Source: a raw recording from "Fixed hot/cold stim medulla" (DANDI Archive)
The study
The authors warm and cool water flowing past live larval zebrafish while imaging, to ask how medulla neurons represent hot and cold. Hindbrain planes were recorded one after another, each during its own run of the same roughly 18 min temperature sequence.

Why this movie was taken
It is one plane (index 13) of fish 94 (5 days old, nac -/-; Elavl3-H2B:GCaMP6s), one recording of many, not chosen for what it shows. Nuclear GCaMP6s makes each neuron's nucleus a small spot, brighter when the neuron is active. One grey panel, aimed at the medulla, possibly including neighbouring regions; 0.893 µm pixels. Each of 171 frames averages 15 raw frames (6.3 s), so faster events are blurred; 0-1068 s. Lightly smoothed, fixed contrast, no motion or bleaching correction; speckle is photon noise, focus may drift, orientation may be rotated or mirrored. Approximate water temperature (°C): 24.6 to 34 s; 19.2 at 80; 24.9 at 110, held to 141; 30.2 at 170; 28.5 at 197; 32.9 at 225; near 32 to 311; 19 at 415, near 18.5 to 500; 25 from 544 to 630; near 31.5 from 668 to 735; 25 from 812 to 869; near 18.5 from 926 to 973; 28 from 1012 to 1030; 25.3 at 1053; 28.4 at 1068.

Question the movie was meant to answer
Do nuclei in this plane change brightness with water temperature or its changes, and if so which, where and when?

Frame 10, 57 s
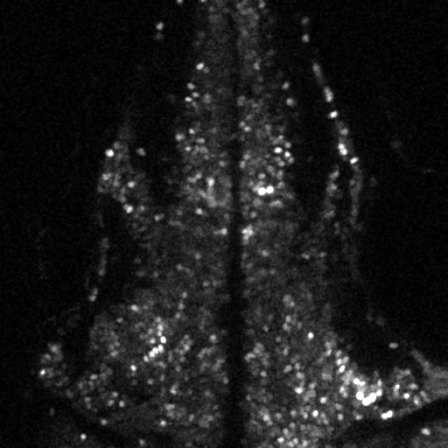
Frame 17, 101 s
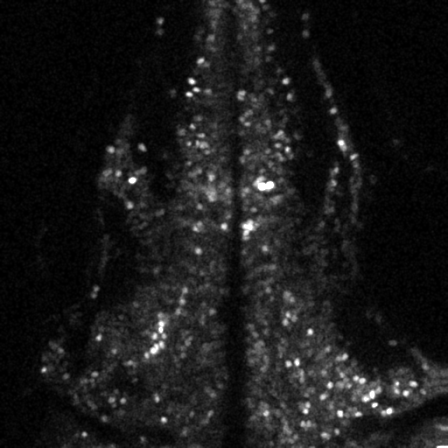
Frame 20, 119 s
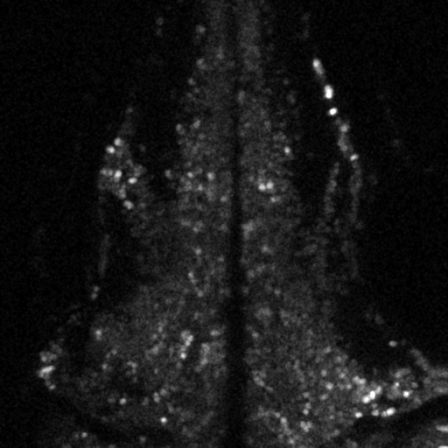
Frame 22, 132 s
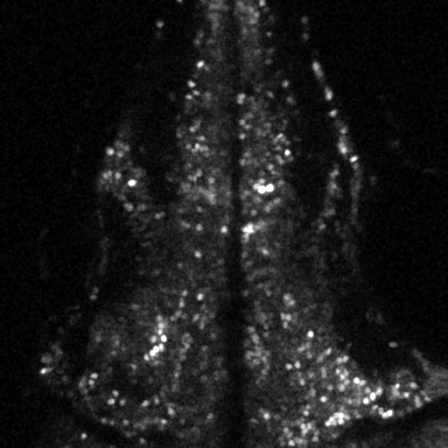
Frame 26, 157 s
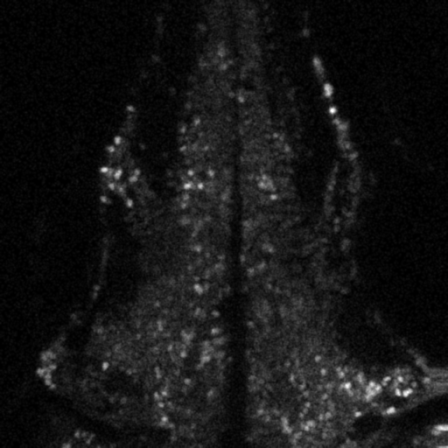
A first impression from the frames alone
A lateral pair of nuclei fires in every large cooling, after a similar delay and a similar temperature drop, whatever the absolute temperature. The pair is bright in the four large coolings (about 50-88, 333-427, 766-823 and 892-942 s). It is at background in the heat holds, late in the 25 °C holds and later in both cold holds. By the notes' onset times and the approximate water record, each response starts about 16-30 s after cooling begins, when the water has fallen roughly 2.5-3 °C. The starting temperature differs: about 29 °C in two coolings and 22 °C in the other two. That is what a detector of relative fall, or a leaky integrator of cooling, would do; an absolute cold sensor would not. The equal drop and delay are inferred at 6.3 s resolution. The delay may include slow heat transfer, nuclear calcium lag and the return of the plane after movement. A rapidly adapting cold input could look the same.

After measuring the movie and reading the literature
Two hindbrain neurons brighten as water cools
In one larval zebrafish, two neighbouring hindbrain nuclei brightened in four of four large coolings, from cool or warm water alike, and the clearer one was dark in steady water, though tissue movement could not be ruled out for every cooling.

Two nuclei in sparse lateral tissue on one side of the hindbrain brighten in 4 of 4 large coolings. The first reader saw this correctly. The inner nucleus (A) peaks at 0.67, 0.56, 0.63 and 0.97 against a quiet 0.00, SD 0.02; the outer (B) follows it at r 0.91.

For A, coldness alone is not the drive. It reaches half its response at 20.7 and 21.7 °C when cooling starts near 25 °C, but at 29.0 °C when it starts near 32 °C, and returns to background in steady cold. An absolute-cold model explains 7% of its variance; a briefly smoothed cooling rate explains 81%. A regressor not fitted to A still gives r 0.68, against 0.35 at most when shifted in time.

The main weakness is movement. The tissue slides with temperature change, and displacement alone explains 56% of A. Matching frames on depth proxies and y-shift, A is bright where other frames at the same displacement are dark for coolings 1, 2 and 4 (3 of 3, 8 of 14 and 7 of 7 active frames), but no frames match cooling 3 (0 of 10). Including slow x drift removes nearly all matches outside cooling 1 and 2. With displacement removed, A and B keep partial correlations of 0.52 and 0.41 and rank only 18th and 45th of 647. Activity is the likelier cause, but is not proven for each cooling.

The finer claim is weaker still. A's half-rise delays are 24-33 s and drops 2.5-3.9 °C. B departs in the longest cooling and ramps in the first heat hold. The four rates are too alike to separate fixed delay, fixed drop and rate. A rapidly adapting cold input gives delays closer to A's than the best rate model does. No model predicts response size: held-out R2 is at most 0.26. Two smaller coolings evoked nothing, one of them while the plane was displaced.

Similar spots occur in 4 of 5 other movies but in none of 643 in fish 90, where the tissue moves with the opposite sign; so a general class is suggested, not shown. The exact pair was not found in plane 15.

The record reports no results and no source paper was found. The nearest paper opened shows mouse lamina I neurons whose cooling responses fade in held cold but follow end temperature. What is left as new is the place, the slow ramps and the 29 °C onset. This is probably a zebrafish case of a known kind. Depth-corrected recording with cooling rate and start temperature varied separately would decide.

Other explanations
1. Rapidly adapting cold input (~30 s): r 0.81, predicted half-rises 23-34 s, nearer A's 24-33 s delays than the best rate model's 18-21 s. Not excluded; about 17%.
2. Displacement/focus as main cause: the tissue moves with temperature change (y-shift against cooling -0.58) and displacement alone explains R2 0.56 of A. Untestable for cooling 3; with x included, almost untestable for 4. Also, cooling spots appear in the movies where y-shift follows cooling with a negative sign (-0.36 to -0.65) and not in fish 90 (+0.30). Against: frames 13-14 bright and 154, 156 dark at nearly the same y/z position, and coolings 1, 2 and 4 matched as above. About 10% as main cause; likely shapes amplitudes and B.
3. Motor, flow or arousal locked to cooling: no behaviour or flow trace, untested; about 7%.
4. Absolute cold sensor without adaptation: contradicted for A; about 1%.
5. Fixed temperature-drop threshold: not separable from fixed delay, since rates span only -0.078 to -0.125 °C/s.

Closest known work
Nearest: PMC8374708 (opened at passages). Mouse lamina I projection neurons respond to innocuous cooling and decline in held cold, as here; but their size follows end temperature, is not affected by rate and is invariant to baseline, with thresholds mostly 22-27 °C. It cites Ran et al. (not opened) for spinal cold responses sensitive to change rather than absolute temperature. That leaves as new only the location (larval zebrafish hindbrain), slow ramps and onset near 29 °C from a warm start.
PMC10624821 (opened at passages): Drosophila second-order neurons track rate independently of absolute temperature, for heating as well as cooling; our A is silent on warming.
PMC4843090 (opened at passages): insect cold receptors excited by cooling, inhibited by warming; peripheral.
PMC10770330 (abstract only): C. elegans, rapid cooling avoidance.
PMC8456632 (opened at passages): zebrafish behaviour, no neurons; cites Haesemeyer 2015 and 2018, not opened.

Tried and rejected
Absolute-cold and band models (R2 0.07, 0.19). Drop models with 60 and 150 s memory. Same-position search in plane 15: at most 0.23, not the pair. B's heat signal as a different nucleus: the maximum moves only 1-2 px, unresolved. First cross-plane table crashed, rerun. Pooled displacement match (21 active frames, A 0.57 against 0.07) mixed coolings and reused dim frames; replaced by the per-cooling test.
Processing: no excerpting gap, all 171 frames used. Averaging 15 raw frames limits timing to ~6 s but cannot create responses of 3-14 frames above 0.3. Clipping touches 2 frames. A single plane without depth correction could create or hide part of a response.

